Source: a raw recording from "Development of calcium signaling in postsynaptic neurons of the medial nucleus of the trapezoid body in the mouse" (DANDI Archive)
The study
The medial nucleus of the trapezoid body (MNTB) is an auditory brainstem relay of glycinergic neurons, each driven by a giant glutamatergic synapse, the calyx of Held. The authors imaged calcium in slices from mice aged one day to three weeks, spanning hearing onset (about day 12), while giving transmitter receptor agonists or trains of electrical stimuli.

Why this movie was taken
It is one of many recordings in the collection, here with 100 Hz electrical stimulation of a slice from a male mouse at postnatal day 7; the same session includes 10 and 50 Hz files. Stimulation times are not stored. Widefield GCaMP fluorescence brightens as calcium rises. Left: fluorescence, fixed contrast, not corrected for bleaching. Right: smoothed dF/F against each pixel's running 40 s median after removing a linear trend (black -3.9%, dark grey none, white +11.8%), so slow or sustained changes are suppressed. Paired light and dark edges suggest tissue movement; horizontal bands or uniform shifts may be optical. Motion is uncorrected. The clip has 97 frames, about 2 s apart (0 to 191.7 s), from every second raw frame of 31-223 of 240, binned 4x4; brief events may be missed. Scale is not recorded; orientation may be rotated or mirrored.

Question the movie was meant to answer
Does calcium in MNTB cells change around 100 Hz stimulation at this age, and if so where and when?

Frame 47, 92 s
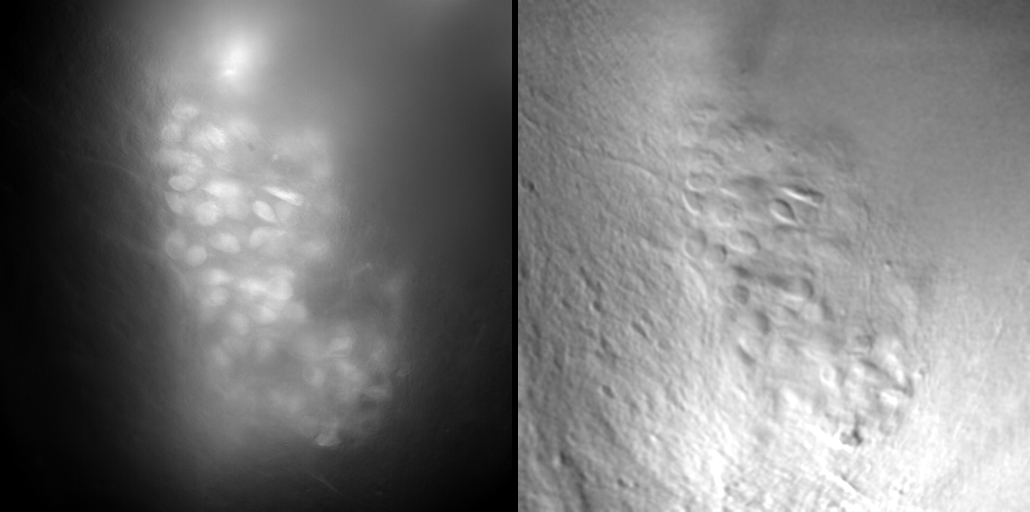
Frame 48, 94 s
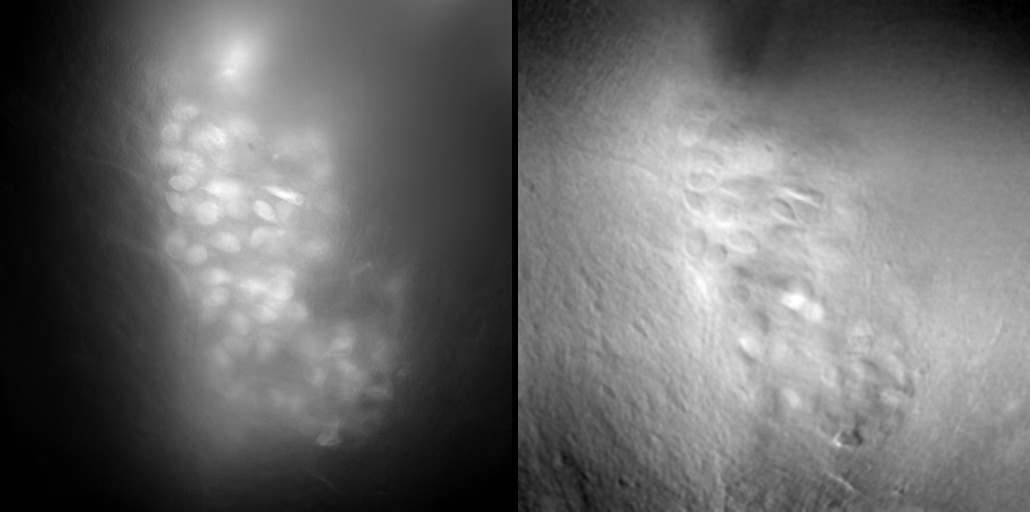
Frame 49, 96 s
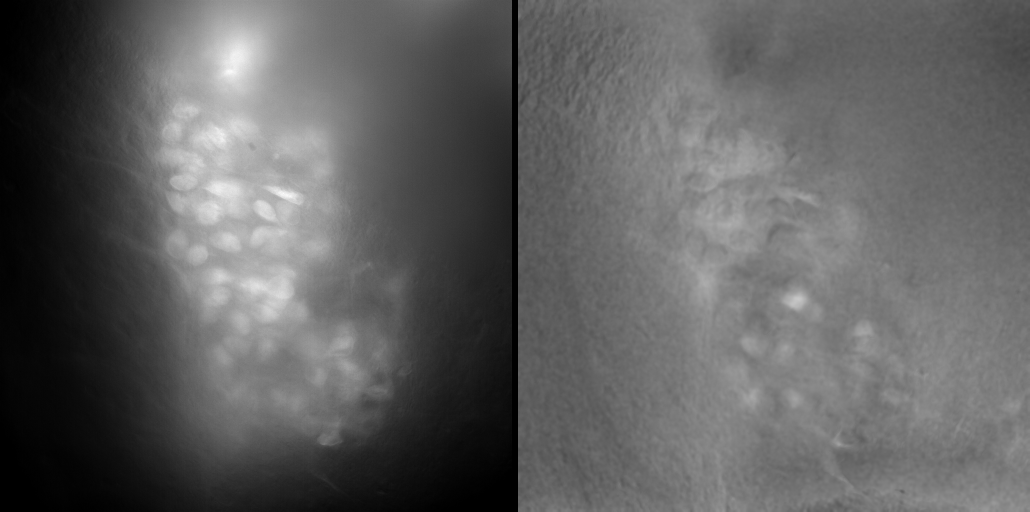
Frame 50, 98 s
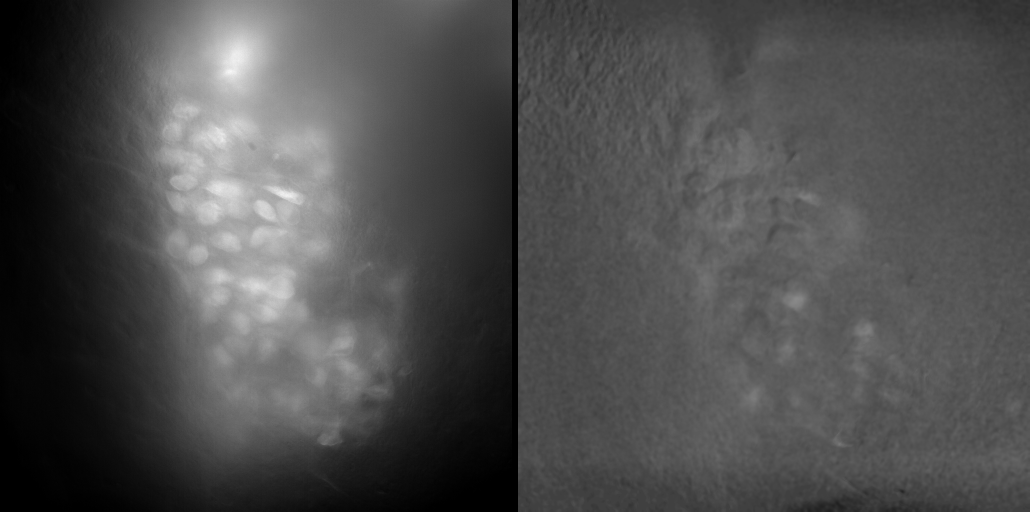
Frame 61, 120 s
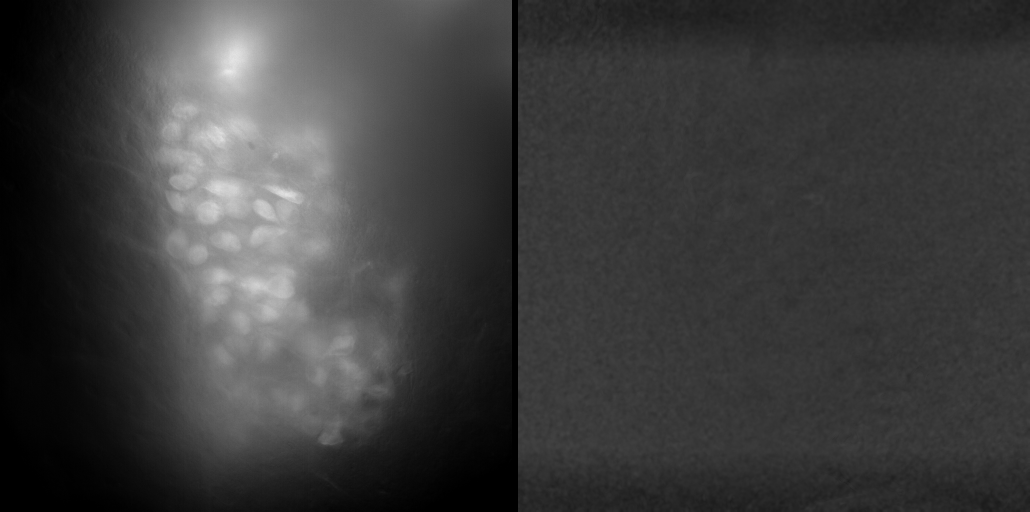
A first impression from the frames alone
One multi-second calcium event, with a few somata filling above a column-wide glow. Seen: fluorescence rises abruptly at 92 s, peaks in the middle column at 94 s and falls smoothly. Several cell bodies stay filled after most displacement rims fade at 96 s. Established: a 100 Hz train can load postsynaptic cells through spike-opened channels and NMDA receptors. Inference: this is the train response. It is the only event combining abrupt onset, selective filling and ordered decay, but no stimulus time is stored and the slice jolts at onset.

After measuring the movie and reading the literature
Stimulated brainstem cells glow, a few more brightly
About two minutes into the recording, as in all four other recordings from week-old mice that were opened, the calcium signal of an auditory brainstem cell column rises and fades within seconds, and at least four cell bodies rise 2.5-3% (on a whole-map measure) above the shared glow.

What cannot be tested comes first: stimulus times are not stored, and no blocker or unstimulated movie was on offer.

In this P7 slice the MNTB column sits steady until 90 s, then rises 7.3% and 8.9% in successive frames and returns near baseline by frame 52. After registration the mid-column peak is 11.5%, tau about 3 s, five times the change in the tissue to its left. The event is real. Its apparent mid-column peak at 94 s is partly made by a dark optical band, since the lower column peaks one frame earlier.

Timing supports a train response. In 5 of 5 P7 movies, this one included, the largest rise falls at frames 46-48. The P21 movie fails this test: its change there ranks seventh and follows a drop. In 204 the response comes with hardly any movement. The paper gives 5 s trains at 1 Hz imaging and a P7 100 Hz mean of 14.6%, close to whole-soma peaks here. Synaptic and direct activation are not separated.

The selective part is smaller than it looks. Four sites exceed a whole-map null; two further hand-picked ones do not, and an automatic list of bright spots finds only 2 of 45. Of the four, one decays cleanly, one partly, two stay up, and the bar had begun rising beforehand. Registration and a motion-blur model leave them in place, but that model also leaves residuals of 2-4% for true drift and dips, so focus is not fully excluded. Other P7 movies give 5, 1 and 1 such somata, and 204 gives 0 or 1 depending on whether its dips enter the null.

My reading, inferred: out-of-focus light makes the glow, and a few in-focus, strongly driven cells rise above it. The paper's patch data, with about half the cells firing reliably, would allow this; no spikes were recorded here.

One lead remains. In 205 and 204, the same field, the response pattern is stable within a recording (r 0.84, 0.85) but not between them (r 0 to 0.19), while baselines match at 0.93. Two recordings, an uncertain frequency and slightly different sharpness do not carry a claim about recruitment.

Source and novelty: the population response is in PMC13679670; the soma mosaic was not found in the parts read, and its figures were not viewable. A practical point: raw soma values are mostly shared glow (for cell A, 17.3% raw, 5.4% above its ring). This is a known response with cell differences of a known kind.

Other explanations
1. Jolt/focus artefact: for the column event <5%; for the soma excess about 15%. For: sharpness changes slightly and lastingly, B and bar stay up, and real drift or dips in this movie leave residuals of 1.2-4%. Against: excess persists after the slice returns, A and C decay, and 204 shows soma (310,302) with little jolt.
2. Lamp or optical bands: real, distort f47-48, cannot fill single somata; <3% for the whole event.
3. Stimulus by-product: a round refractile object, likely a bubble, in 206 at f48 and a bright blob at the edge of 191; none seen in this field. It weakens 206 and 191 as clean replicates.
4. Spontaneous event: unlikely given the common timing in 5 of 5 P7 movies. Slow single-cell changes not locked to the train do exist (bar before f47; 213,210).
5. Direct current activation rather than synaptic: about 10%, not excluded.

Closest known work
Nearest: PMC13679670 (opened, source). Same: preparation, P7, train-evoked rise, cell-to-cell bimodality of firing. Left over here: a soma-by-soma excess after surround subtraction (4 sites), and its different layout in a second recording of the field. PMC13197447 (opened, passages): weak non-calyceal and strong calyceal inputs to MNTB cells during trains; electrophysiology. PMC11232372 (opened, passages): persistently GCaMP-filled injured neurons in neonatal neocortical slices that do not join evoked activity; ours step at the train. Search abstract only: PMC5823956 (FISSA; haze contamination of soma ROIs), PMC7689866 (developing calyx strengths).

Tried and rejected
Data handling: every second raw frame, 4x4 binning and 8-bit display coding cannot create the event but hide its true onset and peak; the running-median right panel suppresses lasting steps, so all numbers come from the left panel with gamma inverted; there is no projection, and widefield blur creates the glow. Automatic bright-spot ROIs: 2 of 45. Motion/blur regression: did not remove the somata but is not sensitive. Slow rises before vs after the train: 205 1 vs 3; 206 0 vs 14; 204 1 vs 5; 191 10 vs 7; 239 1 vs 0; 188 0 vs 0, so no general delayed response is claimed. 50 vs 100 Hz amplitude: rejected, 206 shows another field and a probable bubble. My first claim that all five other movies repeat was withdrawn: P21 fails.

